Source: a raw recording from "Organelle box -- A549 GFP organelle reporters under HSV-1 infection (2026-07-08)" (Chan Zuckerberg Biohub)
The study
Live A549 human lung adenocarcinoma cells, each well carrying one GFP-tagged organelle marker (SEC61B, TOMM20, TOMM70, PEX3 or ATP1B3), are left uninfected or infected with mCherry-tagged herpes simplex virus 1 (HSV-1) at MOI 3 and imaged on a spinning-disk confocal.

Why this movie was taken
It is one of 32 infected fields (wells B1, C1) for the endoplasmic reticulum marker SEC61B, collected alongside 18 uninfected fields (wells A1, D1) so organelles can be compared with and without virus. Nobody chose it for what it shows. Four panels of one field: top left, GFP-SEC61B, maximum projection that may not span the full cell depth; top right, label-free phase, one plane; bottom left, the virus's mCherry, which fills infected cells, one plane; bottom right, Hoechst (DNA), one plane. Seven frames, at 0, 3, 6, 9, 12, 15 and 18 h after virus was added; 0.351 µm per pixel. Cells can move, divide or detach unseen between frames. Fluorescence is reduced in size, with fixed contrast and gamma 0.7; bright parts can saturate. Bleaching, drift and focus are uncorrected.

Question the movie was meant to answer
Do the ER marker, cell shape, viral mCherry signal and nuclei change over 18 h after virus is added, and if so, when and in which cells?

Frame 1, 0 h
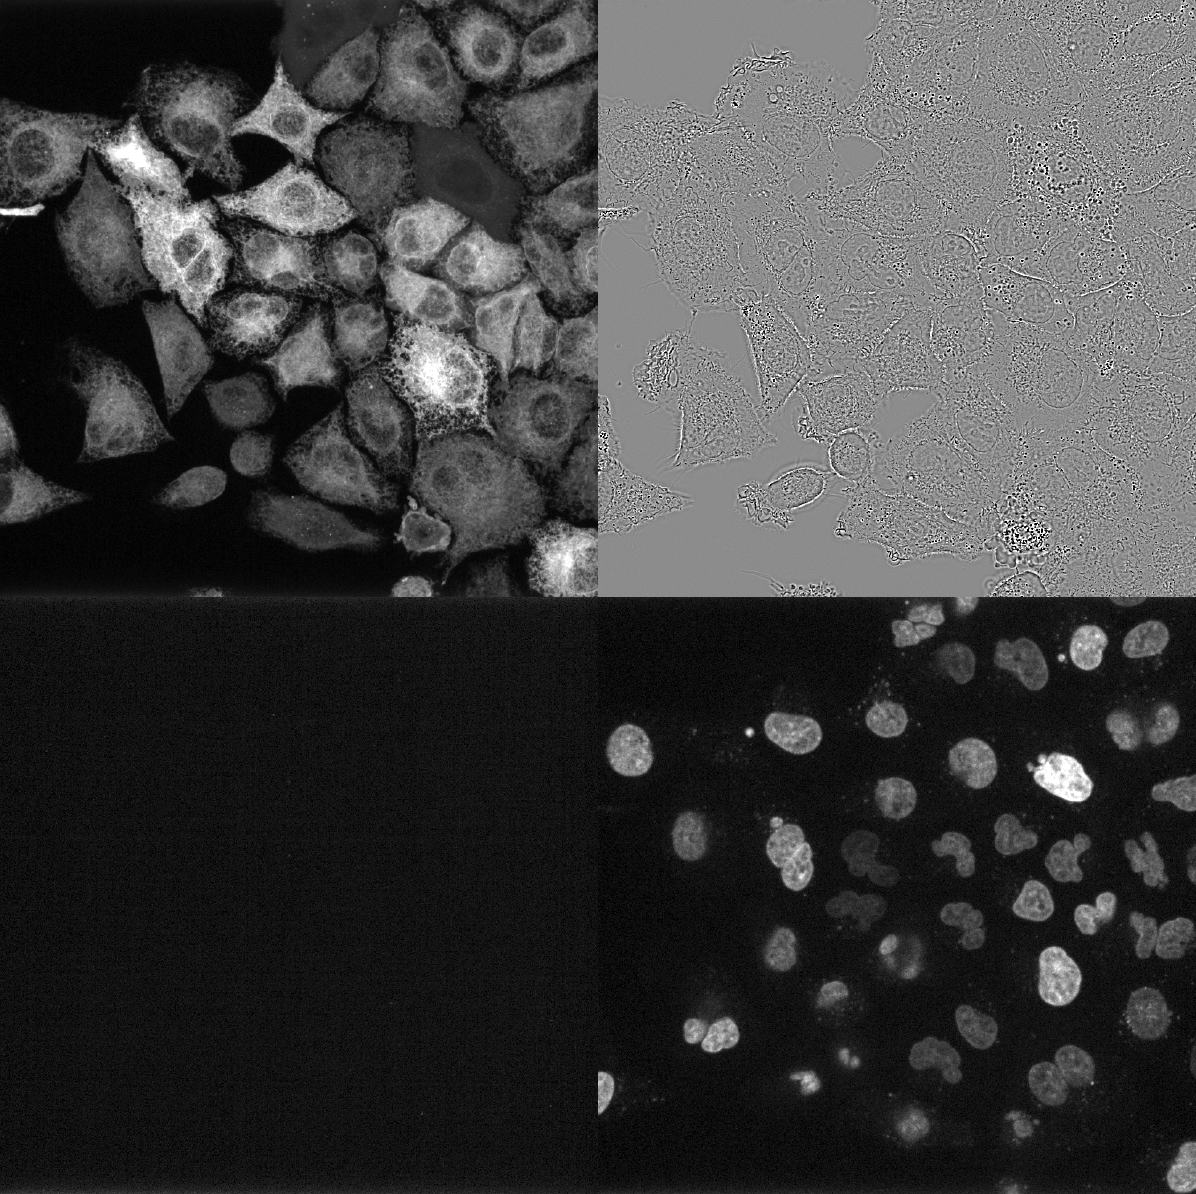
These A549 cells are lung adenocarcinoma cells growing as an epithelial patch with a free edge. GFP-SEC61B, a subunit of the translocon through which new secretory and membrane proteins enter the ER, marks the ER and the nuclear envelope continuous with it. HSV-1 is known to fuse with the cell, ride microtubules to nuclear pores and release its DNA into the nucleus. There it transcribes and replicates its genome and assembles capsids, which leave through the nuclear membranes, while the ER makes its glycoproteins. The experiment asks when this burden reshapes the ER, nucleus and cell.

At 0 h no cell shows mCherry above background, so viral expression is not yet detectable; bound or entering particles could be present unseen. The ER looks organised in most cells, dense around the nucleus, often with a nuclear rim, and thinning to a peripheral mesh. SEC61B level varies widely, from very bright cells to two nearly dark ones, probably reflecting uneven transgene expression. Most cells are spread and attached, though a few near the free edge are small and rounded. Many nuclei are already lobed or apparently fragmented, and Hoechst brightness varies, so irregular nuclei alone cannot later be taken as a viral effect.

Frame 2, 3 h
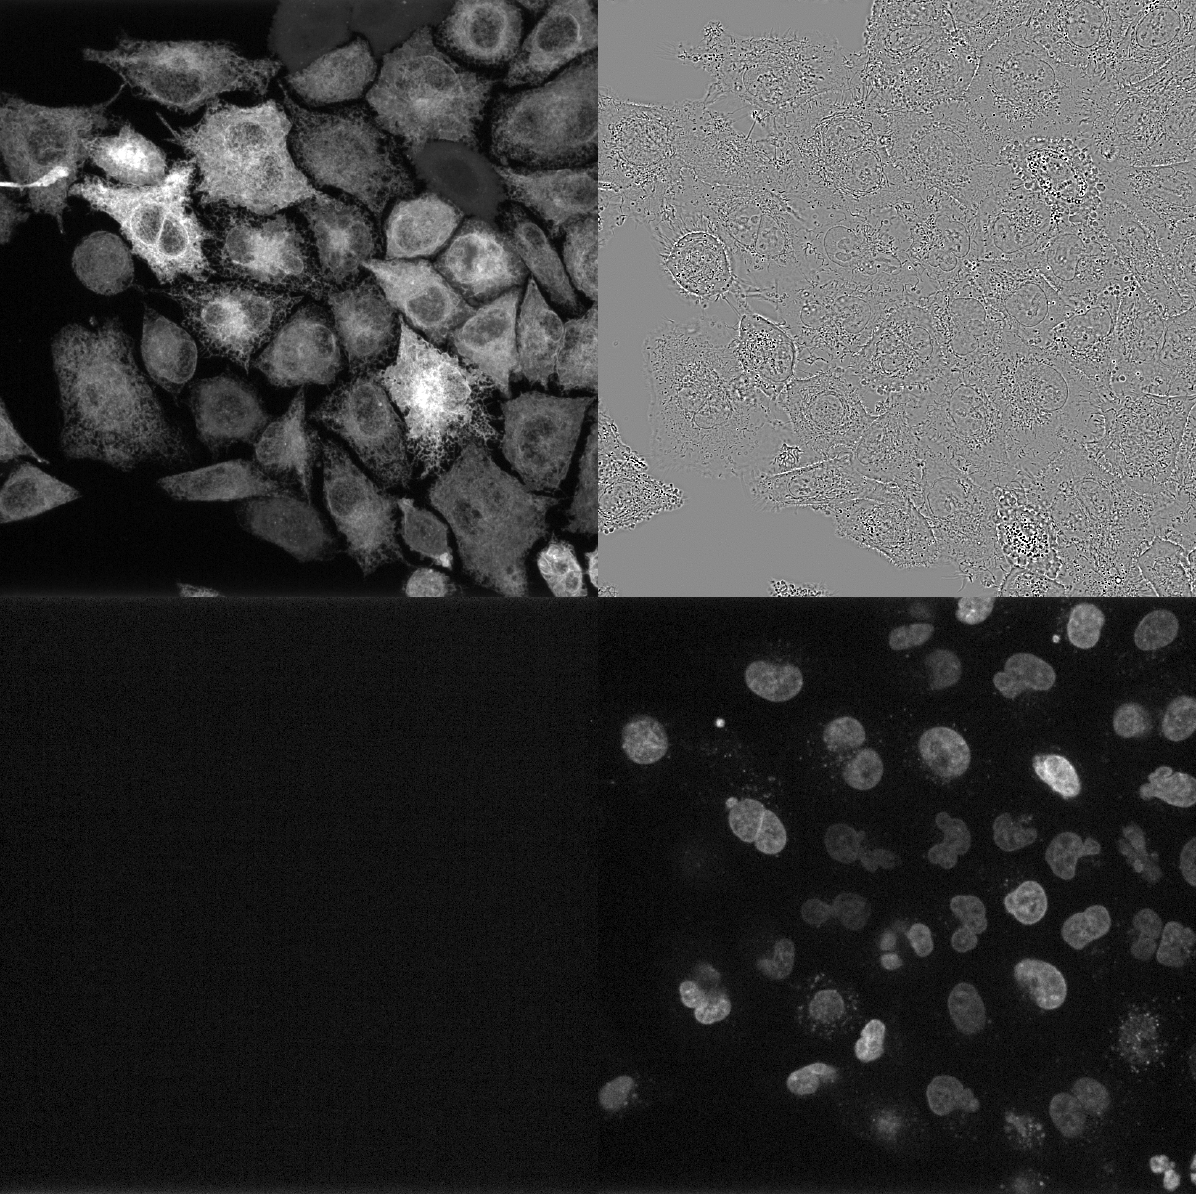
The infection, if under way, is still silent at the reporter: no cell shows mCherry above background at 3 h. In other HSV-1 infections, the immediate-early protein ICP0 is detectable by 2-3 h (PMC7948757), so the viral program could be running before enough mCherry has been made and matured to detect.

The main change is among the bright-ER interior cells. Two that lay side by side at 0 h, each with one nucleus, now appear as one broad outline with both nuclei close together and no ER boundary between them; its total SEC61B about equals that of the two cells. This is probably an early cell fusion, though tight overlap is possible. Incoming virions of some hyperfusogenic strains fuse cells before viral proteins are made (PMC10892784); whether that happened here is unknown.

Elsewhere the A549 cells stay spread and motile. The small rounded cells near the free edge have spread or elongated. Conversely, a spread cell at the opposite part of that edge has rounded, with diffuse SEC61B, no visible nuclear rim and its DNA blurred out of plane, as in mitotic entry or detachment. Lobed nuclei persist, with no consistent new change in DNA.

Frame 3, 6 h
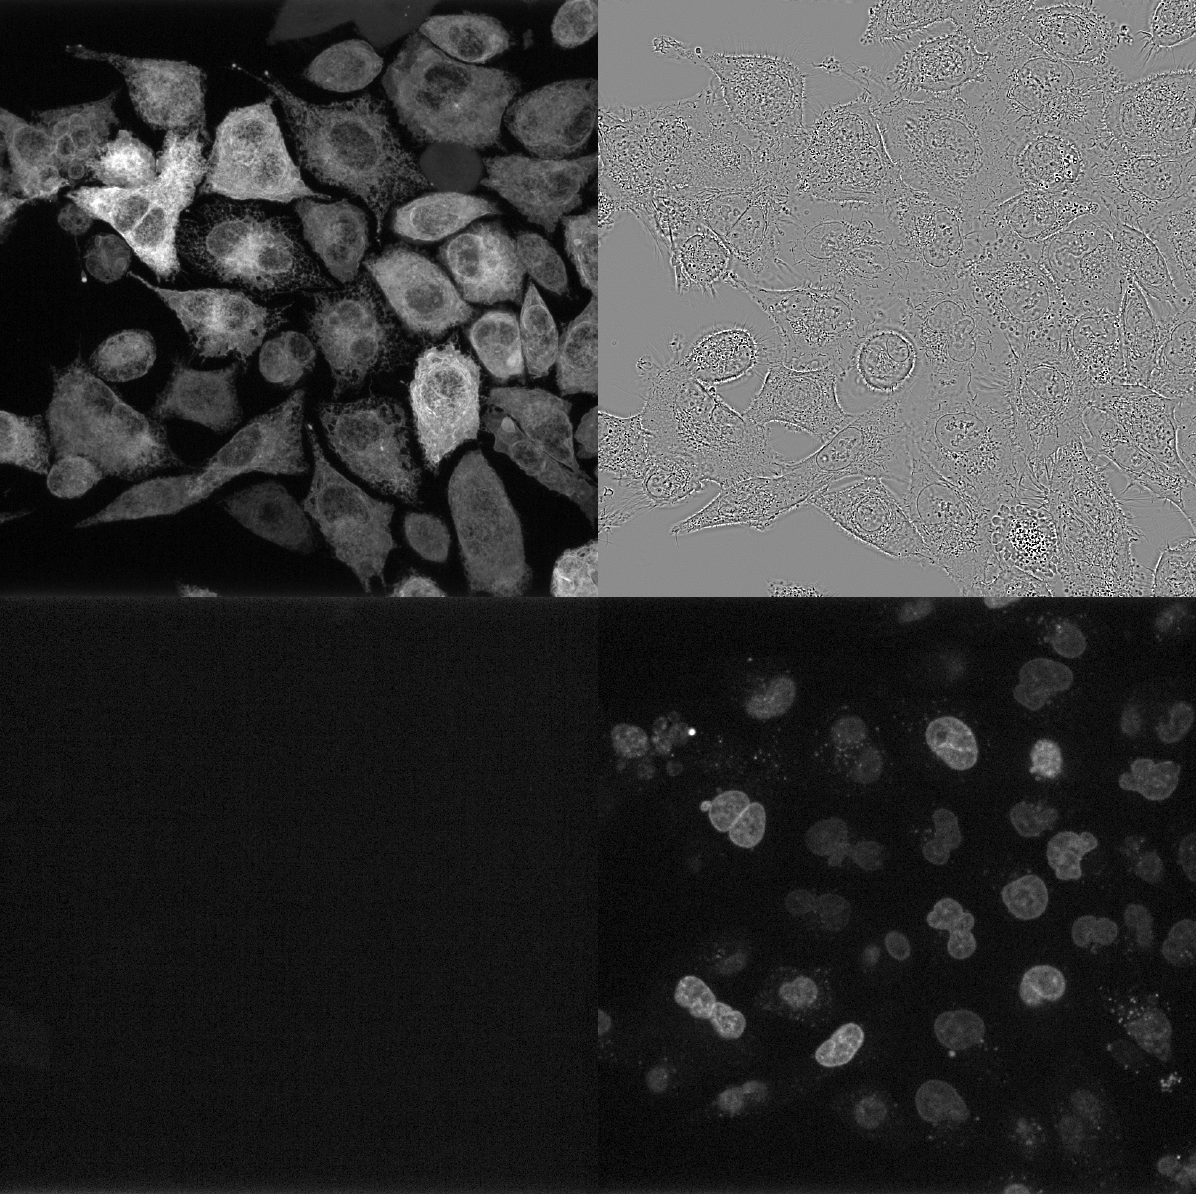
The epithelial patch is losing spread area. Cells are pulling in their margins, so gaps open between neighbours and the area covered by SEC61B-labelled cells falls from about 69% to 61% of the field. The brightest SEC61B cell has drawn its lacy periphery into a compact oval, a large cell near the lower edge has narrowed, and a formerly flat interior cell is now round. Uninfected fields imaged the same way keep spreading over these hours, so ordinary motility or imaging stress is a poor explanation; early HSV-1 cytopathic effect, with actin and adhesion remodelling, is likelier. SEC61B looks denser where cells contract, probably from thickening rather than new ER.

The first mCherry is emerging at the limit of detection, in a bright-ER cell at the outer edge and in the SEC61B-poor cell at the upper margin; other cells remain essentially at background. The cell that rounded by 3 h is now replaced by two smaller, unequal round bodies with small SEC61B-rimmed nuclei, so an abnormal division is likelier than fragmentation. Nearby, one cell holds several SEC61B-rimmed nuclear bodies, but its origin was not captured. Hoechst has dimmed, as in uninfected fields, and no nucleus yet shows a convincing chromatin rim.

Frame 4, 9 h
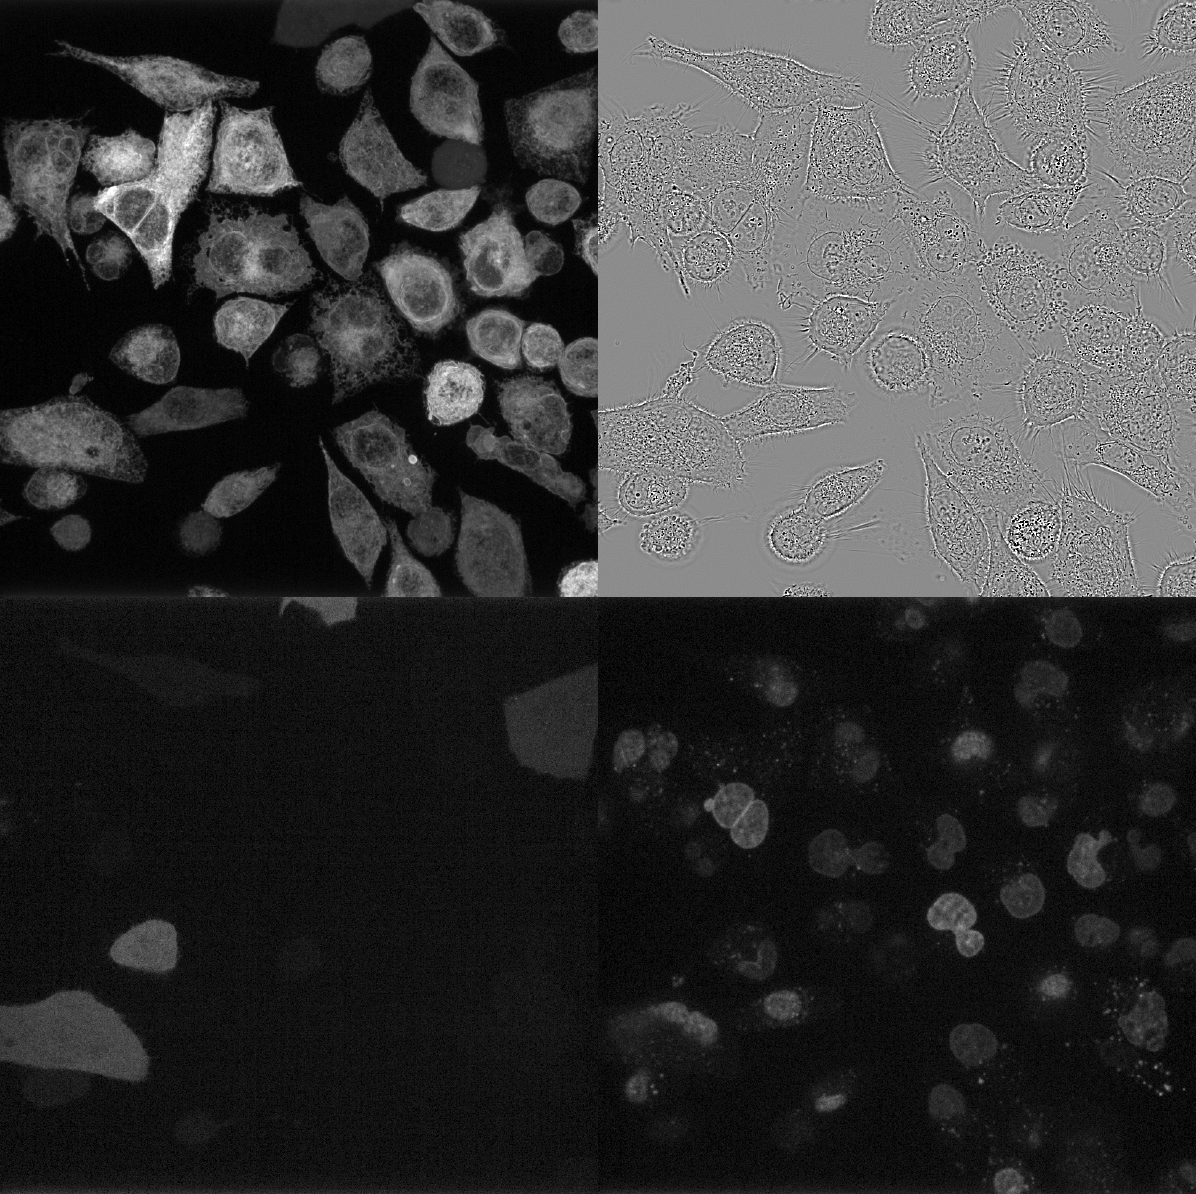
Viral expression has now crossed the detection threshold, in only a minority of cells. Four are clearly mCherry-positive: two at the upper and right margins, a compact cell near the free edge, and a large cell at the outer edge. A few others are faint, including the elongated upper cell. Such staggered onset probably reflects differences in viral dose and in how quickly genomes start transcribing.

The large positive cell has probably formed by fusion. At 6 h its place held two cells separated by a gap: the outer one with the mCherry haze, and a larger neighbour at background. Now one outline reaches the outer edge, contains the neighbour's paired nuclear lobes, and shows mCherry throughout; movement of one cell over or past the other is the alternative.

Some positive nuclei look altered: chromatin forms a crescent in the compact cell and peripheral patches in the right-margin cell. Growing viral replication compartments could be pushing host DNA outward, though focus and pre-existing lobing remain alternatives. The compact cell's ER has gathered into an off-centre mass.

Retraction has spread without tracking mCherry: covered area is down to about 48%, and the cell with the brightest SEC61B at 0 h is now round yet negative. One negative cell has gained bright, round SEC61B bodies, possibly ER whorls or dilations.

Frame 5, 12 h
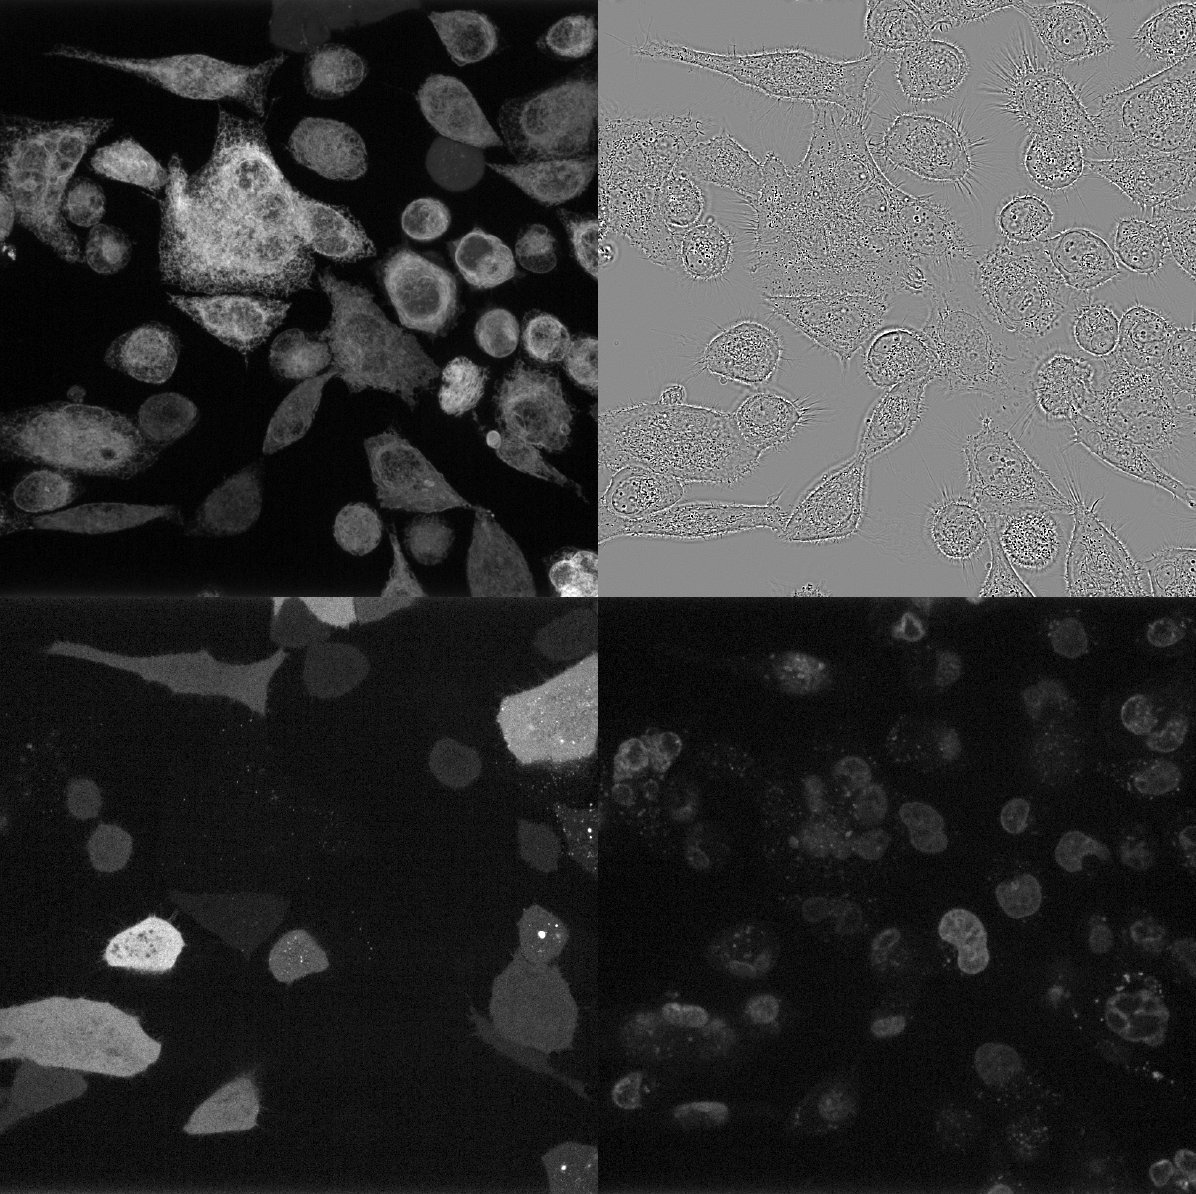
Viral expression is now spreading through the population and intensifying in the first positive cells. About twenty cells, nearly half of those in view, show mCherry, including the elongated cell at the upper edge and several small round cells, while the rest remain negative. This continued stagger fits uneven infection timing, though new spread cannot be excluded. The compact early-positive cell has brightened strongly and contains mCherry-excluding spots, probably vacuoles or organelles. Its ER is more central again, so the 9 h off-centre mass was not lasting.

Chromatin rims are now clear in some nuclei. In a positive cell at the right, Hoechst outlines several dark nuclear domains, strengthening the case for replication compartments displacing chromatin.

The most striking change is among the interior cells: separate cells, some with bright ER and one with a dim ER mesh, have given way to one broad, multinucleated SEC61B expanse of fairly even brightness without clear internal borders. Pooling of bright and dim ER into one level favours fusion, plausibly by viral glycoproteins, over simple overlap, although the expanse still lacks clear diffuse mCherry. The brightest round cell has shrunk further and its nucleus is no longer outlined; it is still negative, so contraction remains uncoupled from the reporter. The large early-positive cell keeps its peripheral ER mesh, so expression does not quickly collapse the ER.

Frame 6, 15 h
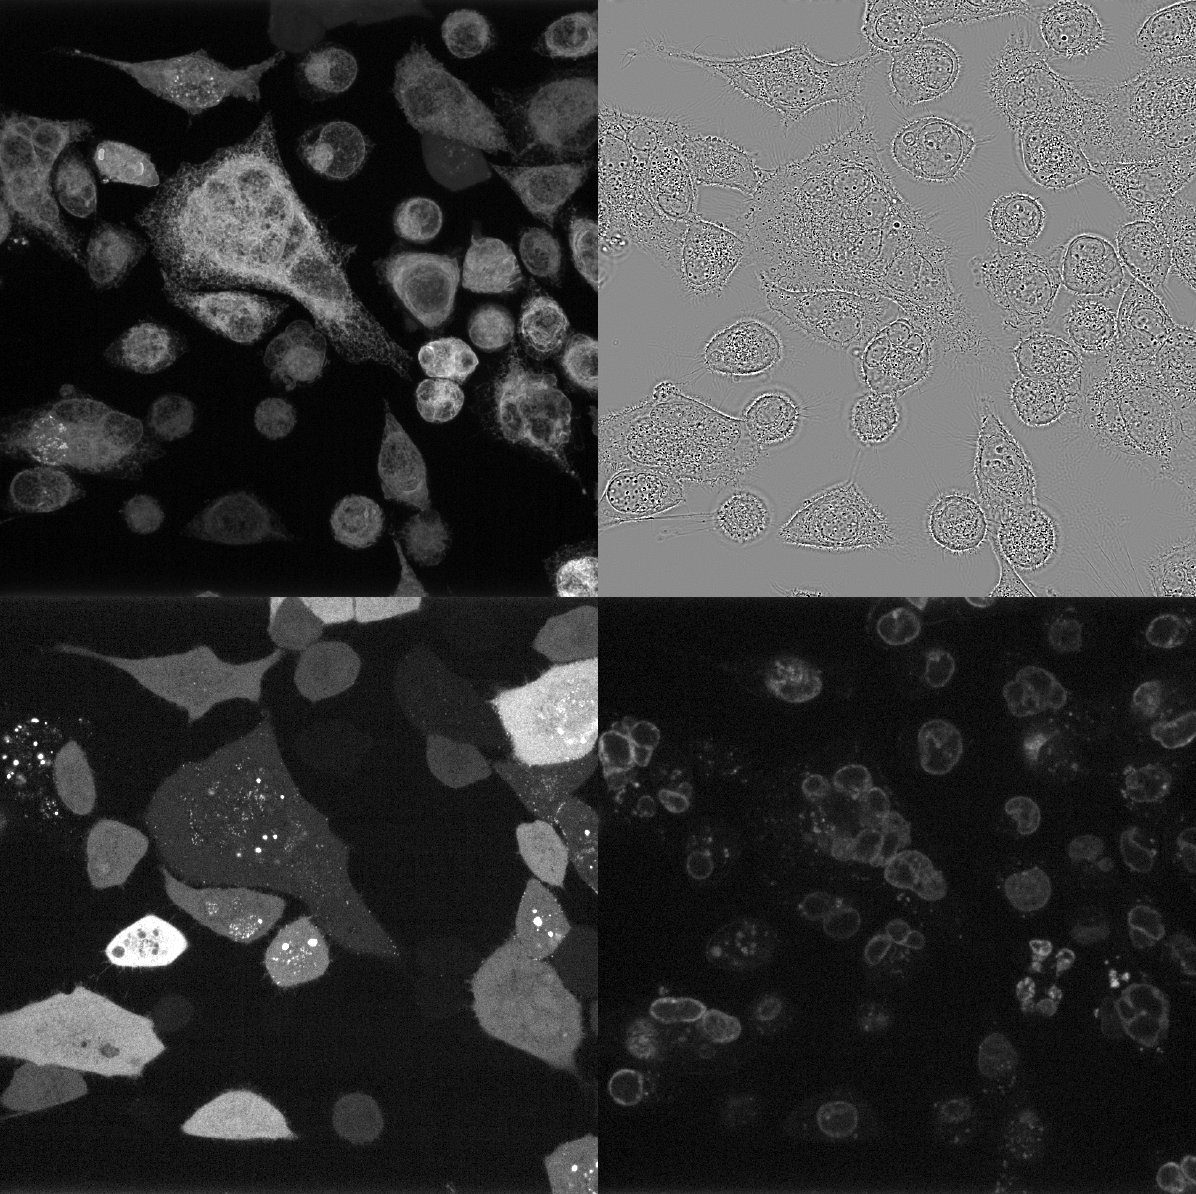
The infection has moved into most of the population, and the 12 h multinucleated expanse now looks like a true syncytium. Diffuse mCherry fills it evenly within one outline, its nuclei have gathered into a cluster, and both its ER and the cluster extend to where the dimmer neighbour and its large nucleus lay, so it has probably absorbed that cell. In other HSV-1 infections, gB, gD and gH/gL on cell surfaces drive such fusion. The brighter-mCherry cell below keeps its own border, so fusion is selective.

Chromatin is now drawn into rims in many nuclei, about half of those that can be scored and few in uninfected fields, consistent with expanding replication compartments (PMC6832731). Bright mCherry puncta have multiplied near nuclei, possibly lysosomal or aggregated reporter, and vacuoles have enlarged in the compact early-positive cell.

ER responses diverge: two rounded cells, one positive and one barely so, have an off-centre SEC61B mass, while the elongated upper cell and large early-positive cell gain bright SEC61B puncta, in the latter mostly over one of its nuclei. A small mCherry-negative cell beside the syncytium also has bright SEC61B rings and rods. The bright round cell, still close to background in mCherry, is now two bodies, each with several SEC61B-rimmed nuclei. Those rims and the paired bodies suggest abnormal division more than apoptotic fragmentation.

